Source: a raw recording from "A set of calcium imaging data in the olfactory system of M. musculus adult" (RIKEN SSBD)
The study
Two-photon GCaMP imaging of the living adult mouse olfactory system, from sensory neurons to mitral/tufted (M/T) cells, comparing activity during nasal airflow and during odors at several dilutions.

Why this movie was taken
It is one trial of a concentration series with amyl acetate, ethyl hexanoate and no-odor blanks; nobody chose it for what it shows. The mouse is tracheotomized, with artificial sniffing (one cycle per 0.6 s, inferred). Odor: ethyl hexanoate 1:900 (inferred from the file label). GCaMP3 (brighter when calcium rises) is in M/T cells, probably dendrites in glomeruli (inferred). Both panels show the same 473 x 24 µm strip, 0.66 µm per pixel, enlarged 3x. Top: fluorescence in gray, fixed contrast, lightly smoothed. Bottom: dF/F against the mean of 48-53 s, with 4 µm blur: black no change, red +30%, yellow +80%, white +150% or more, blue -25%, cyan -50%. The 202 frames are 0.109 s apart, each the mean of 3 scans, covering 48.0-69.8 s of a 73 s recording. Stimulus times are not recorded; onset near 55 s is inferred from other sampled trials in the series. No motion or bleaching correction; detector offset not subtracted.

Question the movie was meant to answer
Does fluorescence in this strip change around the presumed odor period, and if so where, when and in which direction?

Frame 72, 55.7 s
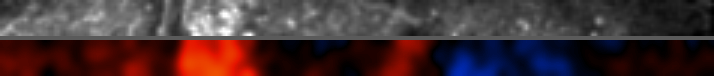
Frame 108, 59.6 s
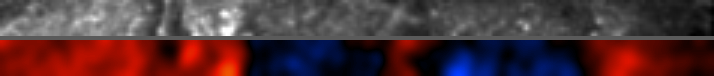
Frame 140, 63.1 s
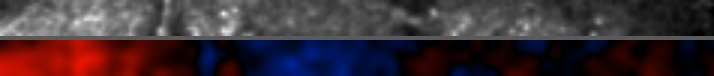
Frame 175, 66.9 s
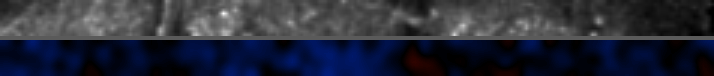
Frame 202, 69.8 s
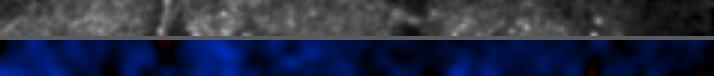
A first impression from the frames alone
Rebound above baseline is delayed about 2.5 s after release and follows the collapse of the distant excited tufts. After recovering near 61.0 s the group stays near baseline at 61.7-63.1 s, and only at 63.5 s reaches its largest crest (about 9% in the notes, more at the bright streak). A simple post-inhibitory rebound should be largest right after release. The overshoot instead comes about 0.7 s after tufts before the first gap halve their calcium at 62.8 s. One guess is two inhibitory layers: a fast one ending with the odor and a weaker one that persists while the late-active tufts fire. A delayed off-response of sensory input or slow drift could look similar, although the return of larger sniff crests is not explained by drift.

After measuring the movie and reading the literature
Slow calcium overshoot after odor suppression, one trial
In one trial, a patch of mouse smell-circuit output dendrites that an odor had quieted climbed back over about three seconds and briefly passed its starting level, but whether this depended on a particular neighbouring patch shutting down cannot be told.

First, what could not be tested: repetition with the same odor (one ethyl hexanoate trial), any causal link (no silencing), and true odor offset (no stimulus record).

In that one trial, a stretch of presumed mitral/tufted dendrite beyond the main dark gap is suppressed while neighbours are excited. Its calcium falls 10-14% and its sniff rhythm nearly vanishes. It turns upward near 60.7 s, crosses baseline near 62.2 s, peaks at 63.6 s and is back by about 66 s. The overshoot occurs in 1 of 1 ethyl hexanoate trial, 0 of 3 amyl acetate trials and 0 of 1 blank. It covers all ten bins of the group and is not lateral motion. Its size is less secure: +7.7% against the 48-53 s baseline but +4.3% against 52-54.6 s, where its peak (6.9) is close to the blank's (5.4).

The reader described a pause and then a jump. Crests rise over four sniffs, and a ramp beats two abrupt steps. Yet a ramp with a second rise at 63.3 s fits better, and a plain ramp imitates that in only 10 of 400 simulations. The pause is therefore modestly favored, after the fact. Averaging three scans cannot create a three-second lag, but coarse sampling of the sniff (about 5.5 frames per cycle) can distort single crests, sparse stills can mimic a plateau, and dF/F scaling sets the apparent height. The excerpt is a 24 µm strip, so other active glomeruli are unseen.

Whether the distant tufts matter cannot be told. They collapse half a second before the peak, and adding them to the first group's signal improves the fit. But the adjacent right-hand group does better (BIC 96.8 against 105.7), and so does a plain ramp (97.2). The tufts cannot be the only source, since most recovery occurs while they still rise. In amyl acetate they collapse at 57-58 s with no overshoot in 3 of 3, although 1 of 3 shows a partial rise; another odor, with other groups still active, makes this weak evidence. The neighbour does not do well there either: the suppressed group sinks again as it declines.

The likeliest account is slow recovery from odor offset with a modest overshoot; mechanism is inferred. Lateral inhibition need not be assumed (PMC8059884). Rebound after odor inhibition is known: 4 of 7 inhibited juxtaglomerular cells (PMC3578271). What remains new is the two-to-three-second lag, seen once, with a slow indicator and unknown stimulus timing. The source paper could not be read.

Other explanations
1. The reader's two layers, the slower carried by the distant tufts A. About 14%.
For: A's fall precedes the final rise; a second rise is modestly favored (10 of 400); adding A to B improves the fit (BIC 124.6 to 105.7).
Against: B+F (96.8), D+F (99.1), F alone (104.4) and a plain ramp (97.2) all do as well or better than B+A; A alone is worst (163.8). In amyl acetate, A halves at 57.0-58.0 s and E does not overshoot in 3 of 3; E moves -8.7 to -10.3, -4.1 to -9.8, and -15.3 to -10.9, so 1 of 3 shows a partial rise. Those trials use another odor with B and F still active, so they weaken but do not exclude it.
Not decisive: E regains most of its loss while A still rises (41 to 55%), and E is suppressed at 55.4 s before A rises. This excludes A as the sole source, but the two-layer guess predicts it.

2. Second release tied to the adjacent group F (22% at 62.1 s to -6% at 63.6 s). About 15%.
For: F is the best single predictor; B+F fits as well as a ramp.
Against: all these traces fall smoothly, so a good fit is nearly guaranteed. In amyl acetate F's fall at 61.8-64 s is followed by lower, not higher, E.

3. Odor washout or a delayed off-response in E's own input. About 9%, untested. A rising after offset suggests slow clearing or adaptation.

4. Slow spontaneous fluctuation, baseline choice or focus change. About 7%. The baseline test keeps it open; lateral motion is excluded, z is not testable.

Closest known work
Nearest, PMC3578271 (opened): odor-inhibited juxtaglomerular neurons in vivo resumed firing rapidly after odor, and 4 of 7 rebounded above prestimulus level, variably between cells and trials; OFF cells also reported. Same: overshoot after odor suppression in the glomerular layer. Differs: juxtaglomerular cells, recorded singly, rapid resumption, no relation to other glomeruli. Left as new: only the 2.5-3 s lag of the overshoot, in one M/T trial.

PMC5955882 (opened): middle tufted cells fire rebound bursts after brief hyperpolarization in model and slice. Differs: fast, in vitro.

PMC8127944 (opened): adds 1 s to its response window because inhibition induces rebound in tufted cells.

PMC8059884 (opened): suppressed M/T calcium is nearly always accompanied by reduced glutamate signal, which weighs against assuming lateral inhibition. No rebound passage found.

PMC11908152 (opened): M/T suppression grows with excitation of other glomeruli; nothing on rebound in the passages returned.

PMC3610170 (opened): apparent offset responses from sniff bursts in awake mice; unlikely with artificial sniffing.

PMC8275716, PMC4219419 (opened): nothing on rebound in the passages searched.

Not opened: Balu and Strowbridge 2007, rebound discharges in mitral cells (cited in PMC8059884); PMC4633092 unavailable.

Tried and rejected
Lateral motion: at most 0.25 px, 0.17 µm. Duplicate frames: none; saturation about 0.04% of pixels. Common drift: C and F lie below baseline while E is above. Bright streak only: no, all ten bins are positive, though weaker at three of them (3.2-5.8%). Detector offset: changing the black level by +0.05 or -0.03 moves the overshoot from 7.7 to 6.4 or 8.9, not its sign. ROI edges: three alternatives give 5.4-10.0%. Baseline window: NOT rejected, it changes the size from 7.7 to 4.3% and reduces the margin over the blank. Abrupt two-step model: worse than a ramp. A-E anticorrelation without odor: absent (pre-odor r -0.16 to 0.59; whole blank 0.02). Larger sniff crests: sniff amplitude 6 before, 1-2 during, 11 at 63.3 s, 7-8 after; real return, but amplitude rises with the mean and adds little independent evidence. Focus change cannot be tested.

